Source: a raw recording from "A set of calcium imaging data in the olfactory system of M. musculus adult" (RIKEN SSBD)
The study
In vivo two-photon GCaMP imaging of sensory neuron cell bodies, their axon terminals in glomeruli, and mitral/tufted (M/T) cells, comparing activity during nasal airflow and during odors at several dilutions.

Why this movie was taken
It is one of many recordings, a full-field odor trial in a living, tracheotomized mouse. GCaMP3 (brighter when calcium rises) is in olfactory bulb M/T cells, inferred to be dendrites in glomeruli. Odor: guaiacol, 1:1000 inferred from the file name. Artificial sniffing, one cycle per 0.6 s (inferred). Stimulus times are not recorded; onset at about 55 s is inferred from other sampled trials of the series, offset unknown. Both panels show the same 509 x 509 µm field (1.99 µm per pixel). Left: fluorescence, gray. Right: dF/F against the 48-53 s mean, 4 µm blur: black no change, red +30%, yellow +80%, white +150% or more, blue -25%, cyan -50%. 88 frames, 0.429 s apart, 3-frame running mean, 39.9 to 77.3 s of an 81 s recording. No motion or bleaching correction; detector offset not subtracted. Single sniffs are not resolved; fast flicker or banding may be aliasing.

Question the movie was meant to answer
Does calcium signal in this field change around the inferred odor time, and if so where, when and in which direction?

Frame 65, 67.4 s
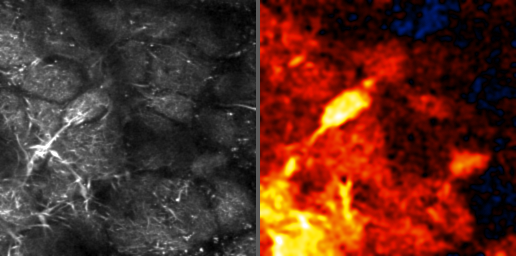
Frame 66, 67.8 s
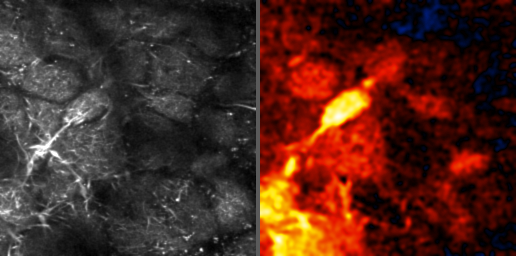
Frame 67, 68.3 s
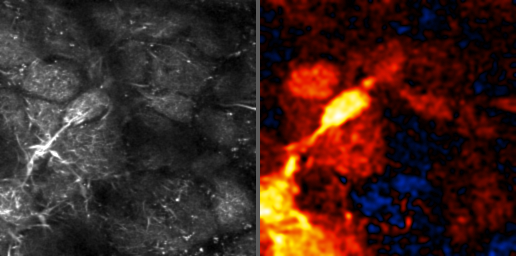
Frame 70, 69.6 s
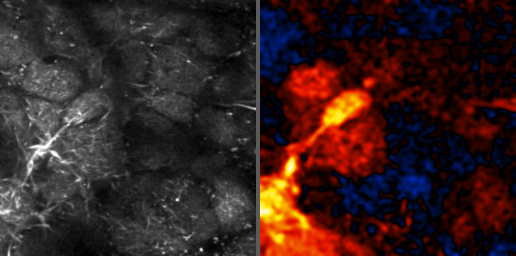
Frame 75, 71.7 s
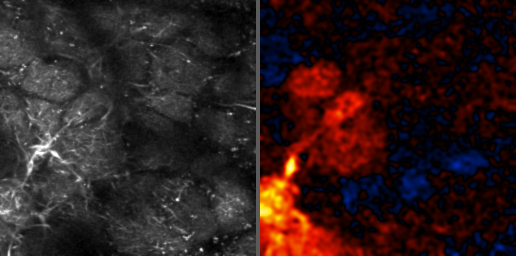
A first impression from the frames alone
A tuft almost silent during odor responds mainly when its neighbours switch off. The frames show this tuft near baseline while its neighbours rise at 55-56 s. It creeps to about +17% by 65.7 s, then climbs through about +24% and +30% to +35% between 67.4 and 68.3 s, just as the lower tufts lose their signal. It ends near 73 s. Its outline sharpens as the surroundings darken, so scattered light is unlikely. Disinhibition at odor offset is the natural guess. A sensory off-response or slow odor washout through a weakly tuned receptor would look similar. The notes report the same step in a second trial.

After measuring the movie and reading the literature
Glomerulus peaks after odor stops in neighbours
In the mouse smell centre, one cluster of output-cell dendrites stays near rest when an odor first arrives, rises slowly during the odor, and jumps to its highest calcium level when most neighbouring clusters switch off, in both of two trials from one field; why is not known.

No test of cause was possible: there is no movie of sensory terminals, no drug, no second odor duration and no flow or valve trace. What can be said concerns timing.

When guaiacol arrives at about 55 s, most of the lower and left field brightens strongly. One round M/T tuft at upper left does not. For about five seconds it rises only to about +10%, part of which may be light from bright surroundings, because its fine dendritic texture stays at or slightly below baseline. It is a pit between glowing flanks.

It then climbs at roughly 2.4% per second in both trials, to +25 to +30% at 67 s. As most neighbours collapse at 67-68.3 s it steps to about +50% and is nearly back by 74 s. The step is 8 to 9.5 times the baseline scatter, involves every core pixel, and occurs in 2 of 2 trials. The first reader's observation is real, but about half of the response precedes the switch. Running-mean averaging blurs the step; it cannot create it, since 17 of 256 tiles rise and 116 fall in both trials.

Three of 12 tuft regions step up in both trials: this one, a right tuft suppressed during odor, and a weak right-mid tuft near threshold. Six step down. Thus something at the presumed offset raises a minority of tufts as others fall. Release of inhibition is a reasonable account of that step.

The measurements also speak against a simple version. Between 57 and 60 s five neighbouring or distant switch-off tufts lost as much signal on average as at offset (0.62 and 0.57 against 0.66 and 0.62), yet this tuft gained only 0.02 to 0.04, against 0.20 to 0.23 at offset. Its ramp follows time better than neighbour decline, the suppressed tuft does not ramp, and a persistently active tuft directly below steps down. A model of drive minus inhibition ranked only 12th of 55 arbitrary tuft pairs. I therefore withdraw graded disinhibition and hold release at offset at about 0.4, barely ahead of an input that already has this shape (0.38). Published dual imaging finds slow M/T dynamics closely matched by glutamate input. Airflow change at valve switching remains possible.

Offset-excited M/T glomeruli are known. A 2026 study describes anticorrelated ON and OFF patterns in M/T dendrites and proposes release from inhibition. A 2013 study shows juxtaglomerular OFF cells following odor duration, and OFF responses in 2% of responding glomerular regions. The source paper could not be opened. What remains is one repeatable example, in one field, with a ramp before the step.

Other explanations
1. The sensory or glutamatergic input already has this time course (slowly rising drive, receptor-level suppression lifting, recovery from depolarisation block, or preference for falling concentration), about 0.38. For: slow facilitating and suppressive M/T signals are mirrored in glutamate input; the ramp follows time rather than neighbour activity. Against: a rise when odor falls needs a non-monotonic or inhibited input; simple washout would decay, not step. Not testable: no terminal movie.

2. Nasal airflow or pressure change when the odor valve switches, exciting airflow-sensitive tufts, about 0.12. For: three separate tufts step together. Against: the signal lasts about 5 s, the ramp precedes the step, and this tuft shows no comparable jump at onset. Flow traces are absent.

3. Delayed excitation timed from odor onset, coincident with offset, about 0.06. Same-frame steps in other tufts speak against it; odor duration was not varied, so 2 of 2 trials cannot exclude it.

4. Scattered or out-of-focus light as cause of the step, about 0.02. Core rises as ring falls, profile is flat-topped, fine texture follows. It may supply part of the +10% early in the odor.

5. Motion, focus, global brightness, duplicated recording or processing, about 0.02. Shift at most 0.1 px, 116 of 256 tiles fall while 17 rise, trial residuals uncorrelated. The 3-frame mean, blur and gamma can smear the step and set its apparent one-second rise but cannot create opposite-sign changes.

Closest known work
Nearest, opened: PMC13066794 (iScience 2026). M/T glomerular dendrites in awake mice, two-photon GCaMP6f: distinct, anticorrelated ON and OFF glomerular patterns, rebound excitation after suppression, release of odor-evoked inhibition proposed. Same: compartment, method, offset excitation. Differs: awake, 5 s odors, population statistics; here one tracheotomized field with a roughly 12 s response and a ramp before the step. What is left as new is only that detail in one glomerulus.

PMC3578271 (opened in part; 2013): juxtaglomerular OFF cells whose latency follows odor duration; 2% of responding glomerular regions were OFF. Differs: mostly interneuron somata, but has the duration test missing here.

PMC8059884 (opened in part; eNeuro 2021): slow facilitating and suppressive M/T signals already present in glutamate input. Supports the presynaptic rival; no offset step found in the passages read.

PMC11908152 (opened in part; preprint 2025): non-monotonic concentration responses of M/T glomeruli attributed to interglomerular inhibition; could predict a rise as concentration falls. Differs: concentration series, not offset.

PMC6367436 (not opened; abstract only): strong lateral inhibition of M/T cells is scarce.

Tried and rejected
- Scattered light as cause of the step: rejected by ring comparison, profiles and texture. Subtracting half the ring makes the tuft look suppressed by about 30% at 57 s, but the bleed fraction is unknown, so this is not used as evidence of inhibition.
- Motion and duplicated recording: rejected.
- Graded release as neighbours adapt, my first reading: rejected, since an equal neighbour fall at 57-60 s produced almost no rise.
- Oval drive minus large-tuft inhibition as a supporting model: withdrawn, 12th of 55 pairs. The best pairs include the tuft just below, which shares its slow baseline-return; not interpreted. A three-regressor fit (R2 0.55) was treated as overfitted.
- Shared interruption in oval and lower-left tufts: weakened. Their upticks are small (+0.06 to +0.16), oval begins rising before the step in main, and they fail the 3 SD, 2-of-2 criterion.
- Which changes first, tuft or neighbours: not resolvable; the apparent lead is 0.16 to 0.56 frame under a 3-frame mean.

